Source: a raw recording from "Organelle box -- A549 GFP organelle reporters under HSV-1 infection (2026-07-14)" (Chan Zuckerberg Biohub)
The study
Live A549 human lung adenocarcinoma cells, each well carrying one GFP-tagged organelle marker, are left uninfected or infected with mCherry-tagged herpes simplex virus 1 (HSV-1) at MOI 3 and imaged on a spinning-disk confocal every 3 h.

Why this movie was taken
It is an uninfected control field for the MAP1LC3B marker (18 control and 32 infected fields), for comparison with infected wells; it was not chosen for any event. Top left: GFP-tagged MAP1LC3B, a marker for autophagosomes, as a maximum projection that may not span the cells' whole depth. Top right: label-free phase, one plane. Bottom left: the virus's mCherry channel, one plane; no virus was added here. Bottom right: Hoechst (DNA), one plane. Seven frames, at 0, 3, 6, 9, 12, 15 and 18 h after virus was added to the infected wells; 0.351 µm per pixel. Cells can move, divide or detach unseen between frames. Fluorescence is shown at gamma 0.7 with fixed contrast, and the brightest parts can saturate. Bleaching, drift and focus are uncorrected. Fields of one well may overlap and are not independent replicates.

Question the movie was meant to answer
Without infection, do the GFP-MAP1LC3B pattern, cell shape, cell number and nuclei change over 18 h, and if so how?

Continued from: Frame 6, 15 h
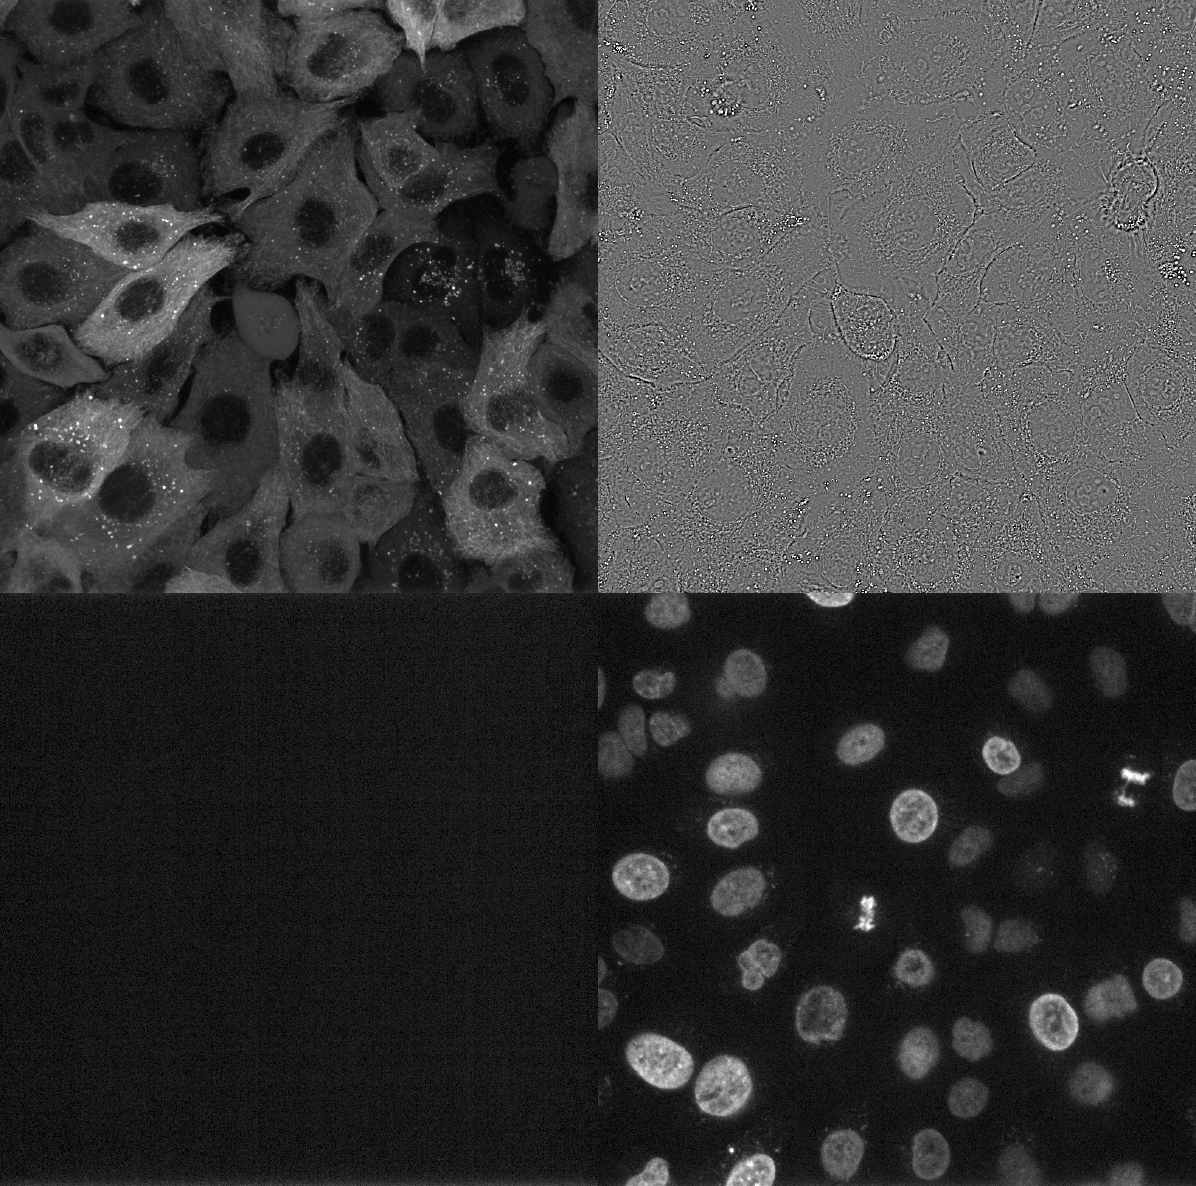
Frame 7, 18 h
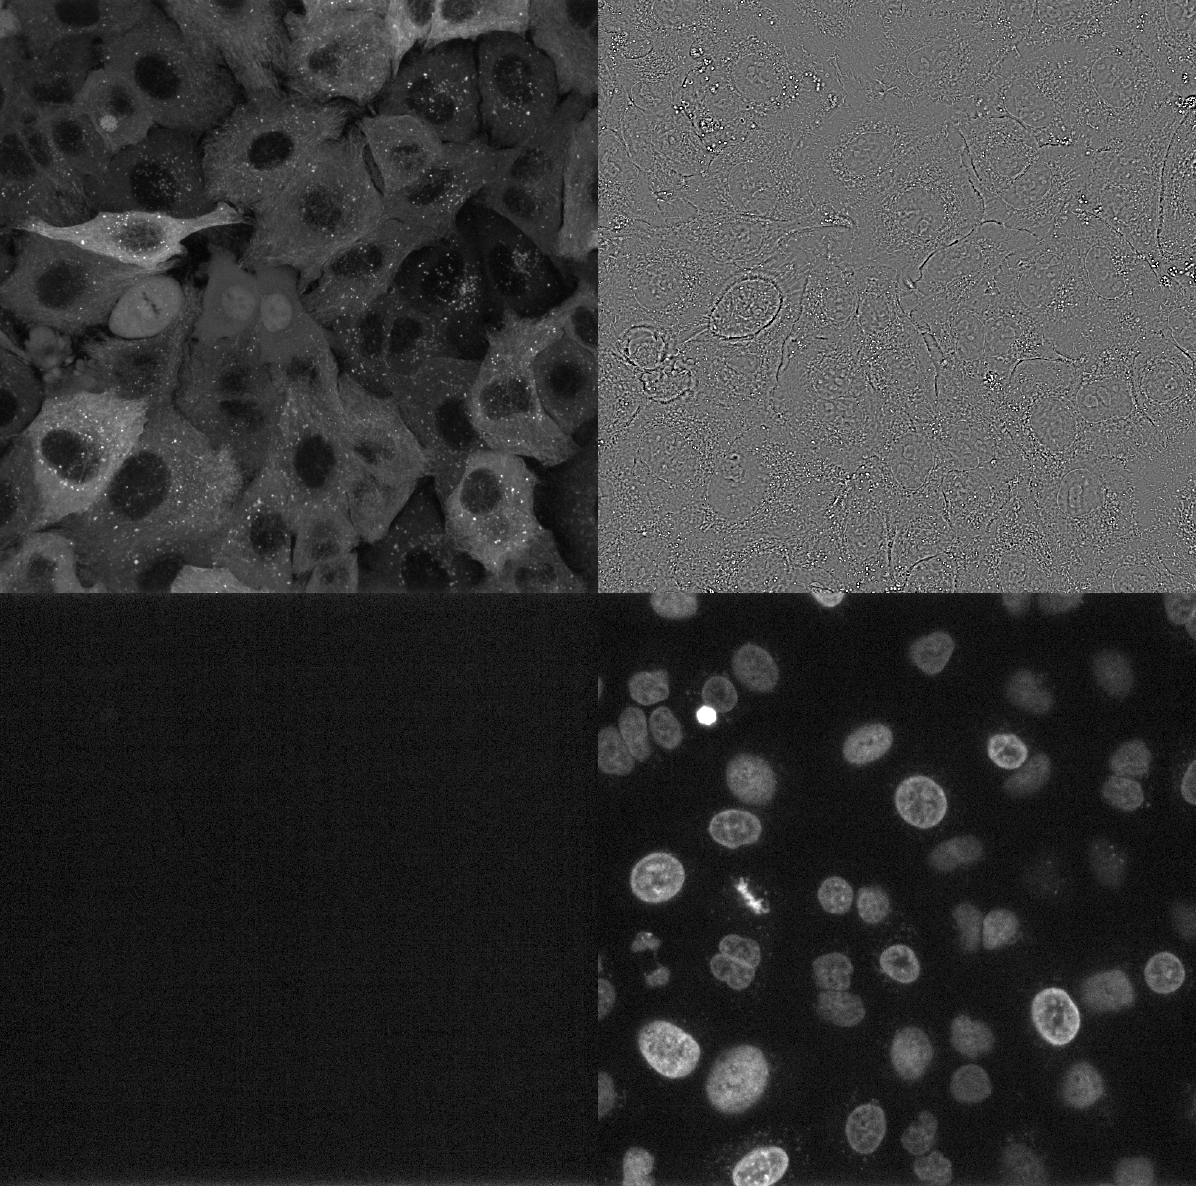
Both daughters of the nuclear-LC3 cell have rebuilt their nuclei, and both again hold more LC3 there than in the cytoplasm, by roughly 1.3 to 1.5 times. The pattern was therefore re-established after mitosis, probably by import or nuclear retention. The upper-right anaphase cell also has two interphase daughters, with no visible bridge remaining.

Division continues: the lower cell of the bright pair has rounded around a metaphase plate, its LC3 mostly diffuse. The large nucleus below the former gap has become two, and a cell in the lower centre has split into two with a visible boundary. The multilobed nucleus now resolves as two tightly apposed nuclei with no LC3 boundary between them, so a binucleate cell is likely, though overlapping cells remain possible. At the left edge, two blebbing bodies contain irregular chromatin joined by a thread, probably a faulty late division, though death is possible.

At upper left, an intensely Hoechst-positive sphere about 6.5 µm wide lies on or in a small spread cell, beside its intact nucleus. It is probably an apoptotic remnant, perhaps engulfed; its GFP signal may be LC3 or autofluorescence, since it also shows faintly in mCherry.

The bright lower-left cell has lost its largest puncta. Over 18 h, bright puncta stayed roughly constant in total while nuclei rose by about half, so puncta per nucleus fell. No viral mCherry signal appears.

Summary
Uninfected A549 cells carry out basal autophagy while they crawl, spread and divide. LC3 is mostly soluble, and puncta mark membranes it has coated. Puncta rise when formation outpaces lysosomal clearance and fall when the reverse holds.

At 0 h, spread cells bordered open space, with mostly diffuse LC3 and puncta clustered beside some nuclei. By 3 h one cell at the gap was packed with large puncta, which had largely dispersed by 6 h. Large puncta also appeared in both new daughters of one cell at 9 h and declined later.

A first division was evident by 6 h and a second by 9 h. By 12 h several more had occurred, and migration, spreading and division had nearly closed the gap. At 15 h one cell was in metaphase and another in anaphase; both had paired daughter nuclei at 18 h, when a further cell was in metaphase. One pair separate at 12 h seemed to have rejoined as a binucleate cell by 15–18 h. Death was rare: one compact, DNA-dense body at 18 h is probably apoptotic. No viral mCherry signal was visible.

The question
This field answers largely. Number clearly increased: from about 38 nuclei at 0 h to nearly 60 at 18 h, including edge nuclei and possible migration into view. Divisions at 6, 9, 12, 15 and 18 h account for much of this. Shape changed through spreading and crowding, with rounding at mitosis (15, 18 h). Nuclei stayed mostly smooth and in interphase, with added mitotic figures, smaller daughters and a few lobed forms. Early differences in sharpness probably reflect focus. Typical LC3 brightness within cells hardly changed. Puncta fluctuated in individual cells (3, 6, 9, 15, 18 h), and the brightest dipped field-wide at 6 h and recovered at 9 h, biologically or through focus. Bright puncta totalled about 740 at 0 h and 690 at 18 h, so the count per nucleus fell by about 40%, from roughly 20 to 12. Two other control fields, one from this well and one from another, fell likewise. Division sharing puncta among smaller daughters is a plausible cause, but less formation or faster clearance is possible. The counts depend on threshold, flux cannot be read, and three fields cannot represent all 18.

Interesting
1. One cell kept about 1.7–1.9 times more LC3 in its nucleus than its cytoplasm through 12 h, and both daughters again had more there at 18 h, whereas most neighbours excluded it. In COS-7 cells soluble EGFP-LC3 is enriched about 1.8-fold in nuclei, exchanges slowly and does not depend on active export [PMC2843706], so retention in large complexes is plausible; an altered, poorly lipidated reporter or different acetylation is possible. The pattern is clear; its cause is unknown. Isolating that clone, sequencing and blotting the reporter, staining endogenous LC3 and photobleaching the nucleus would separate these.

2. Large puncta came and went within 3–6 h, out of step between neighbours. Autophagy may run in bursts, or lysosomal clearance may vary. I am confident of the fluctuation but not of its cause. Imaging every few minutes with tandem RFP-GFP-LC3, with and without bafilomycin, would test it.

3. Some divisions look faulty. One daughter nucleus stayed lobed from 6 to 15 h while its sister became oval, one pair of lobed daughters probably became a binucleate cell after 12 h, and a left-edge pair at 18 h had a chromatin thread. Segregation or cytokinesis errors are plausible, with moderate confidence; overlap could mimic the binucleate cell, and the left-edge pair could be dying. Frequent H2B and membrane imaging with lamin, centromere and caspase markers would tell.

